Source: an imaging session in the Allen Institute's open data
# An echo in the blank: inhibitory neurons of visual cortex in a mouse waiting for a change

A mouse sits still and watches a familiar picture flash on and off. Most inhibitory neurons in its primary visual cortex respond only weakly when the picture appears, and more strongly as it ends. Then, a quarter of a second after the picture has gone, with nothing on the screen, they become active together again. In this recording that late burst, here called the echo, followed about half of the flashes during quiet waiting. It was strongest in layer 1, in cells that showed no rise at the onset of the repeated picture. It vanished when the mouse ran, and it weakened when the mouse gave up the task.

The echo is one sign of a wider division. A small set of interneurons reported nearly every flash. The majority followed the state of the animal and of the network, and answered the screen most strongly when something changed.

## The circuit and the experiment

Cortical inhibition comes from several families of cells. Parvalbumin (PV) cells inhibit the cell bodies of excitatory neurons. Somatostatin (SST) cells inhibit dendrites and other interneurons. VIP cells inhibit SST cells and are recruited by running. Neurogliaform cells, common in layer 1, deliver slow inhibition to the outermost dendrites. Here all inhibitory families were targeted with the same calcium indicator, jGCaMP8s, so they could be watched together but not identified. Every family name attached to a group below is a guess.

The session followed 454 interneurons, chosen for clear and stable signals, in one 400 µm wide column of a 3.5-month-old female mouse. They lay at eight depths from 44 to 302 µm, spanning layer 1 to roughly the bottom of layer 2/3. Cells seen at two depths were counted once. Activity is given as ΔF/F, the change in fluorescence relative to a cell's baseline. Each cell was sampled every 93 ms, and finer timing comes from averaging many flashes.

The mouse was at a late stage of training on a change-detection task. One of eight natural images appeared for 250 ms every 750 ms and repeated until another replaced it. Licking after a change earned water. No flash was ever omitted. Five minutes of grey screen came before and after the hour-long task, and ten showings of a 30-second film ended the session.

For 50 minutes the mouse worked well, if impatiently. It caught 109 of 124 changes (88%) and licked at 22% of comparable repeats. Then it quit, answering only 1 of 48 changes in the last eight minutes. Below, a "quiet" flash is a repeat during which the mouse neither ran nor licked.

## 1. One flash produces three beats

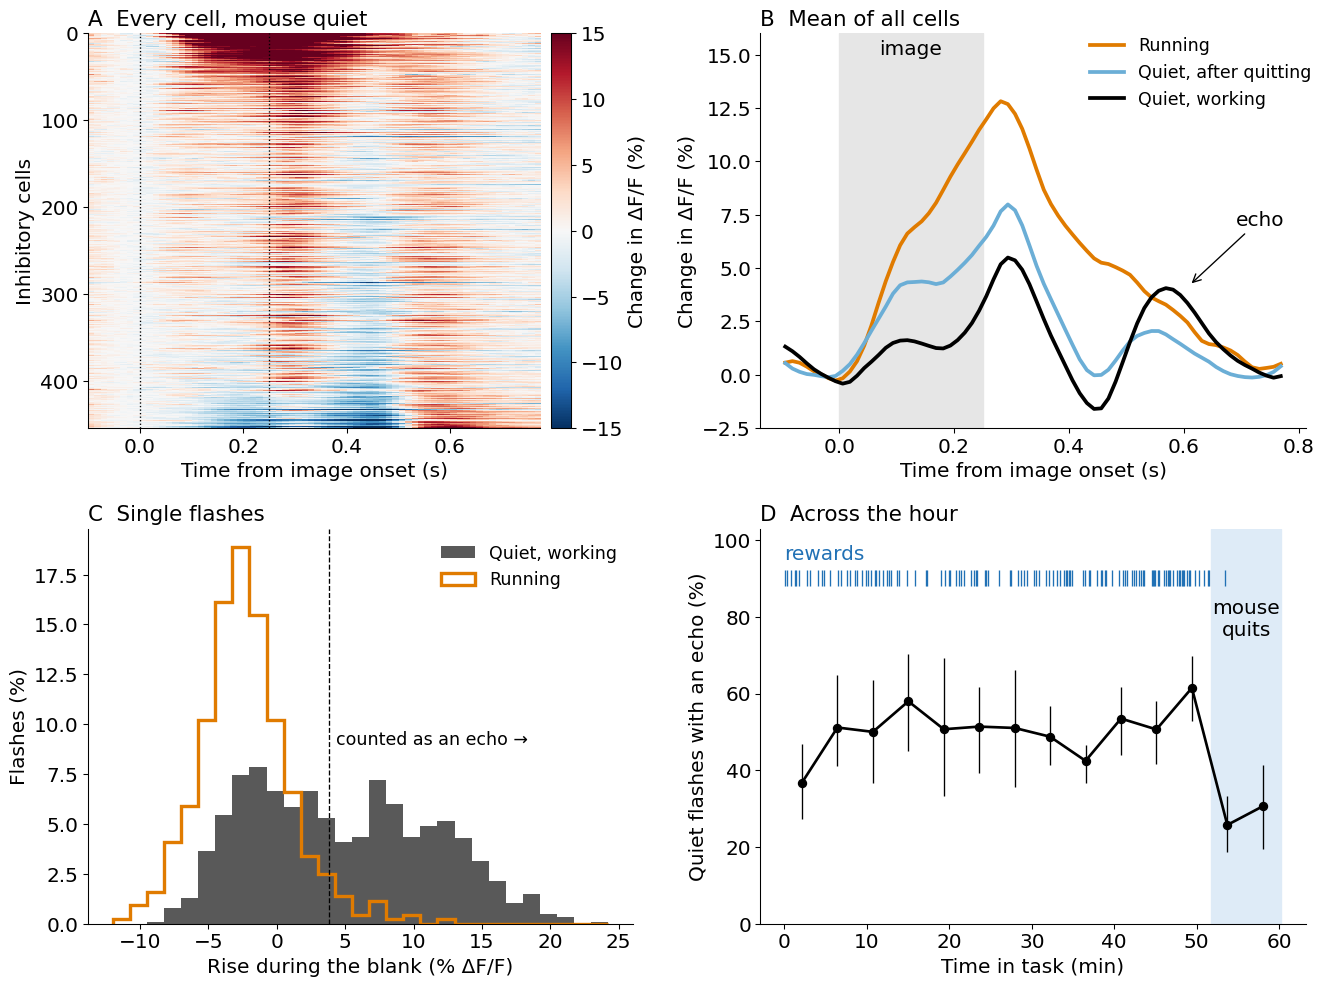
Across 1,702 quiet flashes, the population rose three times per flash (panels A and B). The rises reached half height at about 60, 250 and 500 ms after image onset, a rhythm of 4 to 5 per second. The second beat carried activity to its highest point. It began too early to be simply a response to the image disappearing, and its timing ranged from 218 to 266 ms depending on the image. A trough followed at about 440 ms. The third beat, the echo, peaked near 570 ms.

From its trough, the echo averaged 4.0% ΔF/F (95% interval 3.6 to 4.5), about as much as the second beat. The rise at image onset was 2.0%, or 3.3% when no earlier echo was still fading. The echo exceeded a shuffled-timing control in 73% of cells. It was just as large (4.3%) on the 734 flashes when the wheel was completely motionless. The surrounding mesh of inhibitory axons and dendrites, the neuropil, also echoed, so weak echoes in single cells may be partly borrowed light. Yet 76% of cells kept a positive echo, and 56% a significant one, after the whole neuropil signal was subtracted.

The echo was a poor copy of the picture. Its pattern across cells identified the image on 26% of held-out flashes, against 48% for the onset response and 12.5% by chance.

Other work has described 3 to 5 Hz oscillations evoked in mouse visual cortex (Einstein et al., 2017), strengthened by familiarity (Gao et al., 2021) and tied to the loop between thalamus and cortex (Nestvogel and McCormick, 2022). The echo is probably one cycle of that rhythm: a brief network silence followed by a rebound. Because the image lasted about one cycle, this session cannot tell whether its onset or its offset sets the clock.

## 2. The echo belongs to quiet waiting

On single flashes the echo tended either to happen or to fail (panel C). The responses formed two overlapping groups, one near zero and one near 10% ΔF/F. The column acted as a unit, with echo size in shallow and deep cells correlated at 0.87 from flash to flash.

Running abolished the echo and left a smooth decay, both before and after the mouse quit. Counting as an echo any rise larger than 95% of those seen during running, 51% of quiet flashes echoed while the mouse was working. Only 14% did during bouts of licking. One echo did not make the next more likely (49% after an echo, 51% after a failure).

A rhythm of stillness might be expected to grow once the animal stops working. It shrank. The echo followed 57% of quiet flashes in the last eight minutes of work and 28% after the mouse quit (panel D). Its size stayed lower when time since running or the number of repeats was matched. The signal was not simply fading, because the most visually driven cells increased their onset response from 15% to 19% ΔF/F over the same interval. Still, the mouse quit only once, and pupil size was not available. It also ran more after quitting, so it may have become more aroused.

The echo said little about what the mouse did next. Premature licks were slightly more common after an echo (28%) than after a failure (24%). The mouse answered 85% of the 59 changes that came just after an echo and 89% of the other 70. The echo probably marks a state in which the circuit is free to oscillate. Nothing here shows that the animal uses it.

## 3. The image and its echo recruit different cells

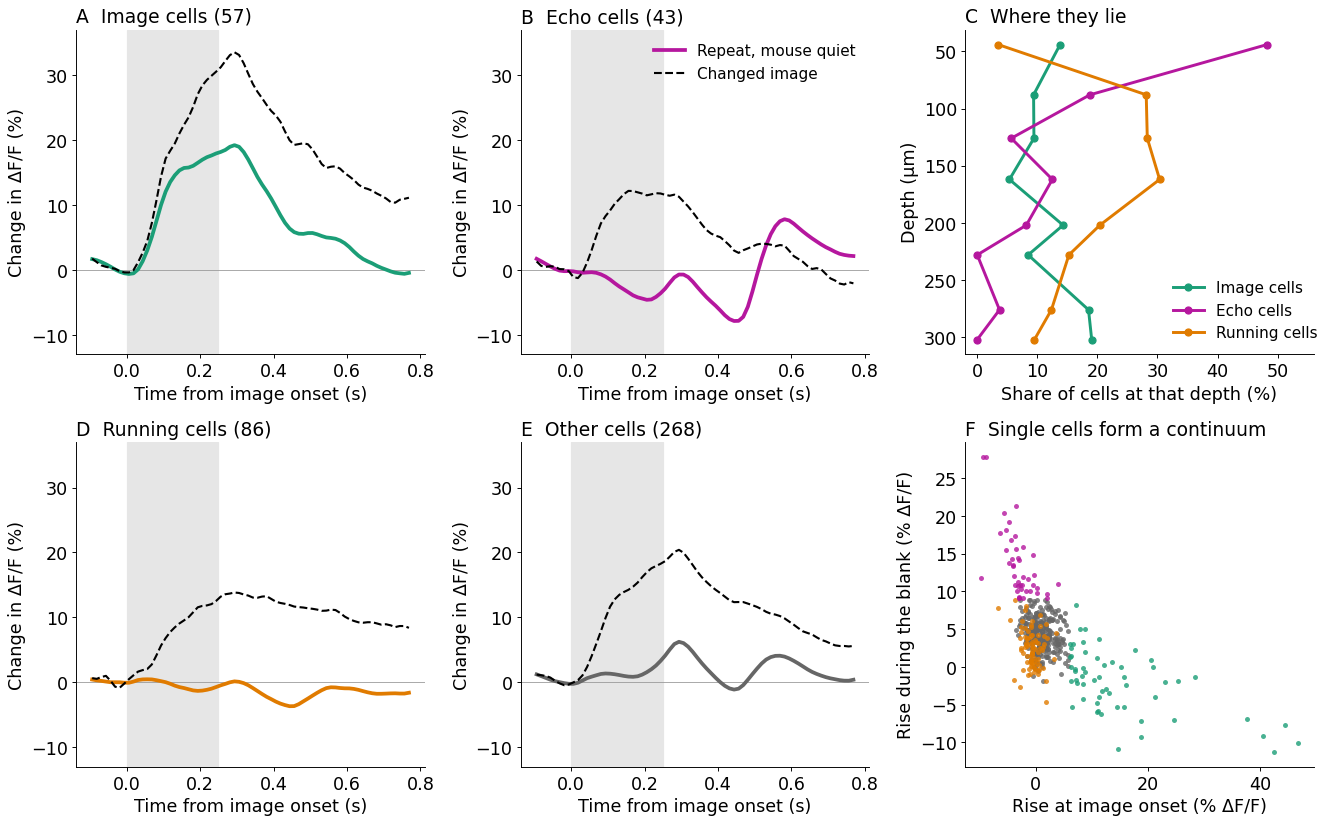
Three groups stood out from the remaining 268 cells. They are the ends of a continuum (panel F), with boundaries chosen for description.

**Image cells** (57 cells, 13%) rose by more than 6% ΔF/F at the onset of quiet repeats, and by 15% on average. They supplied about two thirds of the summed onset response and showed at most a shoulder at the time of the echo. They occurred at every depth and were broadly tuned: the typical one gave at least half its best response to five of the eight images.

**Echo cells** (43 cells, 9%) rose by more than 9% ΔF/F in the blank. They rose by 14% on average and fell by 3% as the image appeared, values that held on flashes not used to select them. The fall was mostly the previous echo fading, being 6% after an echo and 1% otherwise. Their echo was 3.6 times that of the neuropil around them. They made up 14 of the 29 cells at 44 µm and 12 of the 64 at 88 µm, but only 3 of the 203 at 228 µm or deeper (panel C).

**Running cells** (86 cells, 19%) rose by more than 50% ΔF/F when the mouse ran during the task. They hardly responded to quiet repeats. They made up nearly 30% of the cells between 88 and 162 µm and were rare at 44 µm.

Although largest at the top of the cortex, the echo arrived there last. It reached half height at 498 ms at the deepest level and at 516 ms in layer 1, two depths that were scanned simultaneously (95% interval of the lag, 11 to 23 ms). A second simultaneous pair gave a lag of 21 ms. This fits activity climbing from the middle layers, though slower calcium signals in superficial cells could mimic it.

Other work suggests identities. SST cells respond more to familiar stimuli, while PV cells respond less (Hayden et al., 2021). VIP cells are suppressed by familiar images in this task and ramp up between them (Garrett et al., 2020). In auditory cortex, SST cells strongly inhibit layer 1 cells carrying the neurogliaform marker NDNF (Abs et al., 2018). A reasonable guess is that image cells are mostly SST cells, running cells mostly VIP cells, and echo cells mostly neurogliaform cells, though some could be VIP cells.

Echo cells might then be rebounding from inhibition by image cells, but the evidence is weak. These were the only pair of groups whose flash-to-flash fluctuations were opposed, and only slightly (mean correlation −0.10). A stronger early response in image cells did not predict a larger echo (correlation −0.15). A simple rebound from their inhibition is therefore unlikely to be the whole mechanism.

## 4. A change briefly recruits nearly everyone

When the image changed, the division largely disappeared (dashed lines above). The share of cells rising by more than 6% ΔF/F went from 13% on quiet repeats to 83%. Running also widened the response to repeats, but only to 55% of cells.

Echo cells showed the sharpest contrast. They rose by 11.5% ΔF/F on the first flash of a new image and by 0.8% on the second. Image cells slipped only from 21.5% to 19.1%. The echo cells can therefore be driven promptly by a picture, but one presentation is enough to remove that response.

Licking does not explain the recruitment. Cells outside the image group rose by 12.8% ΔF/F on detected changes and by only 3.0% on repeats that drew a mistaken lick. They still rose by 9.8% on 28 changes that the stationary mouse ignored after quitting. The signal thus reports the change largely regardless of the decision. Its likely source is excitatory input that adapts to the repeated image and arrives at full strength when a different image engages fresh synapses.

## 5. Repeated pictures lower the activity of many interneurons

Many cells were less active during the stream of flashes than in front of an empty screen. With the mouse still, 200 cells (44%) were significantly less active in the last minutes of the task than in the grey period that followed, and 110 (24%) were more active. Running cells averaged 19% ΔF/F during flashes and 32% on grey. Image cells went the other way, at 27% during flashes and zero on grey. The effect was weaker at the start of the session, with 120 cells lowered and 88 raised, so state or slow drift may contribute.

Each image set its own sustained level. Outside the image group, mean activity ranged threefold, from 7% to 22% ΔF/F, depending on which picture was repeating. Activity in the last 100 ms of the blank still identified that picture on 98% of held-out flashes. Calcium signals decay slowly, so this need not be a memory.

The obvious explanation is that image cells inhibit the rest. However, the pictures that drove image cells hardest were not reliably those that lowered the others most (correlation −0.22 across eight images, not significant). A withdrawal of background excitation is an equally plausible cause.

## 6. The same division exists with nothing to see

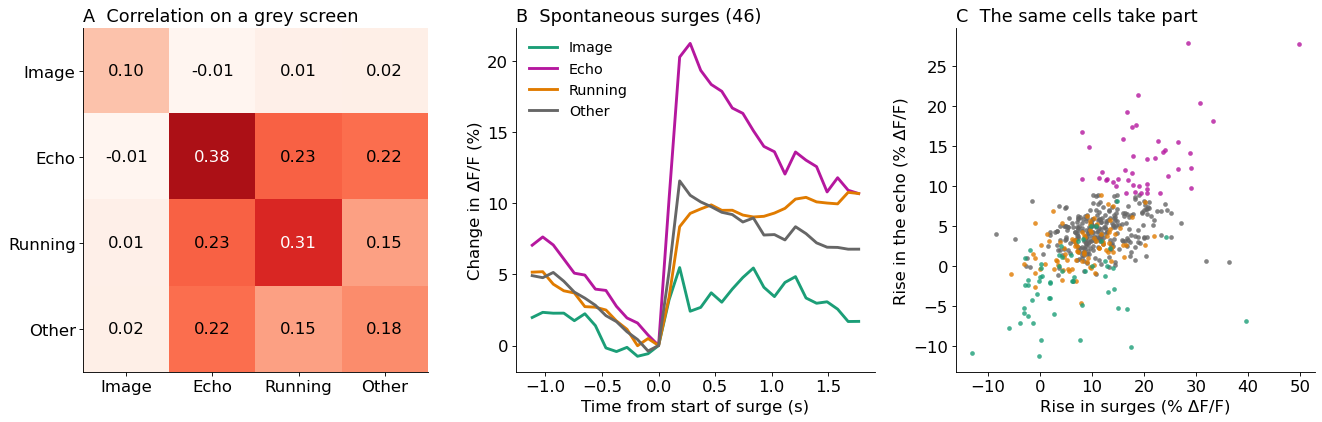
Interneurons were far from silent on the grey screen. The median cell produced about 0.8 inferred calcium events per second, compared with 0.7 during still periods of the task. Over the session, the largest tenth of a typical cell's events carried only 31% of its activity, so rare large bursts did not dominate.

Groups defined during the task remained distinct without it (panel A). In 281 seconds of stillness, echo cells were the most tightly coupled, with a mean pairwise correlation of 0.38. Image cells stood apart. Their correlation with the other interneurons was 0.01, while those others correlated at 0.19 among themselves (0.11 and 0.22 with milder neuropil subtraction). Pairs that fluctuated together on grey also did so from flash to flash (similarity 0.52, against 0.01 with cell identities shuffled). These figures exclude close neighbours, which could share light.

About ten times a minute the population surged by at least 8% ΔF/F within 0.2 seconds (panel B). Echo cells rose by 20% in these surges and image cells by about 5%. A cell's part in the surges predicted its part in the echo (rank correlation 0.53, panel C) better than its response to a change (0.15). That difference came from the image and echo cells, since among the rest both correlations were near 0.4. A third of the surges coincided with a twitch of the wheel, but the match to the echo survived without them (0.48).

The surges did not come as a sustained 4 Hz rhythm. The flash may therefore impose timing on cells that already tend to be active together. Shared local excitation probably binds the majority, while image cells depend on a separate drive that requires a visual stimulus.

## 7. In some cells, the screen reverses the effect of running

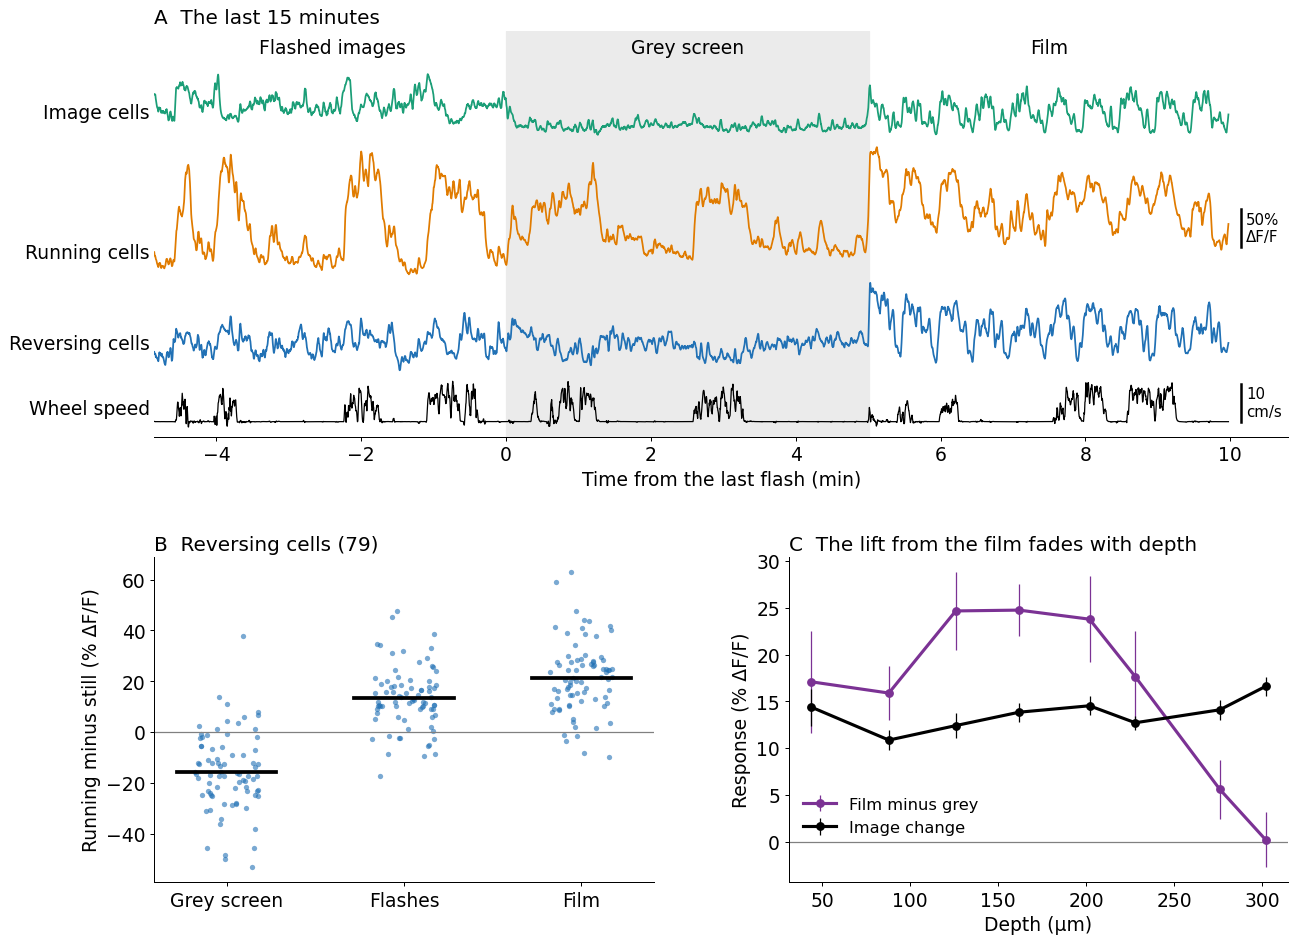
During the late flashes, running raised activity in 80% of cells and lowered it in 2%. Running cells also rose strongly on the grey screen, by 57% ΔF/F (panel A).

Another 79 cells (17%), most of them from outside the three named groups, were suppressed by running during the opening grey period. An hour later, running on grey again lowered these "reversing" cells, by 16% ΔF/F. Yet running raised the same cells by 14% during flashes (panel B). During the film they were 21% higher when the mouse ran, but it ran mostly in the more stimulating scenes, and within the same scenes the gain was about 9%. Fifty were individually suppressed on the later grey screen, compared with one during the late flashes.

The suppression was not created by removing background light, since their uncorrected fluorescence fell by 3% while the nearby neuropil brightened by 6%. The later grey period held only four running bouts, so the direction is better established than the size.

Running is known to affect interneurons differently in different visual contexts (Pakan et al., 2016), and on a grey screen it suppresses most superficial PV cells (Dipoppa et al., 2018). The reversing cells may be such PV cells. Running probably brings them both extra inhibition and amplified visual excitation, with the excitation winning only when there is something to see.

## 8. The film lifts the upper layers

The opening of the film, which also set the mouse moving, produced the highest population activity of the session. On later showings, with the mouse still, cells down to 228 µm stayed 21% ΔF/F above their grey-screen level, and 80% of them were raised. Echo cells and running cells, the groups least responsive to repeated pictures, gained about 30%.

Cells at 276 and 302 µm gained only 3% on average (panel C). They were not unresponsive: about a third rose and a third fell by more than 10% ΔF/F. They followed the film's time course reliably, with a median correlation of about 0.85 between two halves of the showings, and image changes drove them as strongly as shallower cells. The gradient was also present before background subtraction, at 9 to 19% above and 4 to 5% below.

A continuously changing scene may prevent the adaptation that repeated flashes cause, and so keep superficial interneurons active. The film could also be more arousing or less familiar than the pictures, which this session cannot separate from its motion.

## What the session adds

In this one mouse, inhibition during a familiar sequence had a division of labour in time. A minority of cells was active with the picture, and a largely superficial set was most active in the gap. If the latter are neurogliaform cells, the outer dendrites of excitatory neurons would receive slow inhibition just before the next picture is due. That remains a guess. Identifying these cells molecularly, and varying the lengths of the flash and the gap, would test both who produces the echo and what times it.

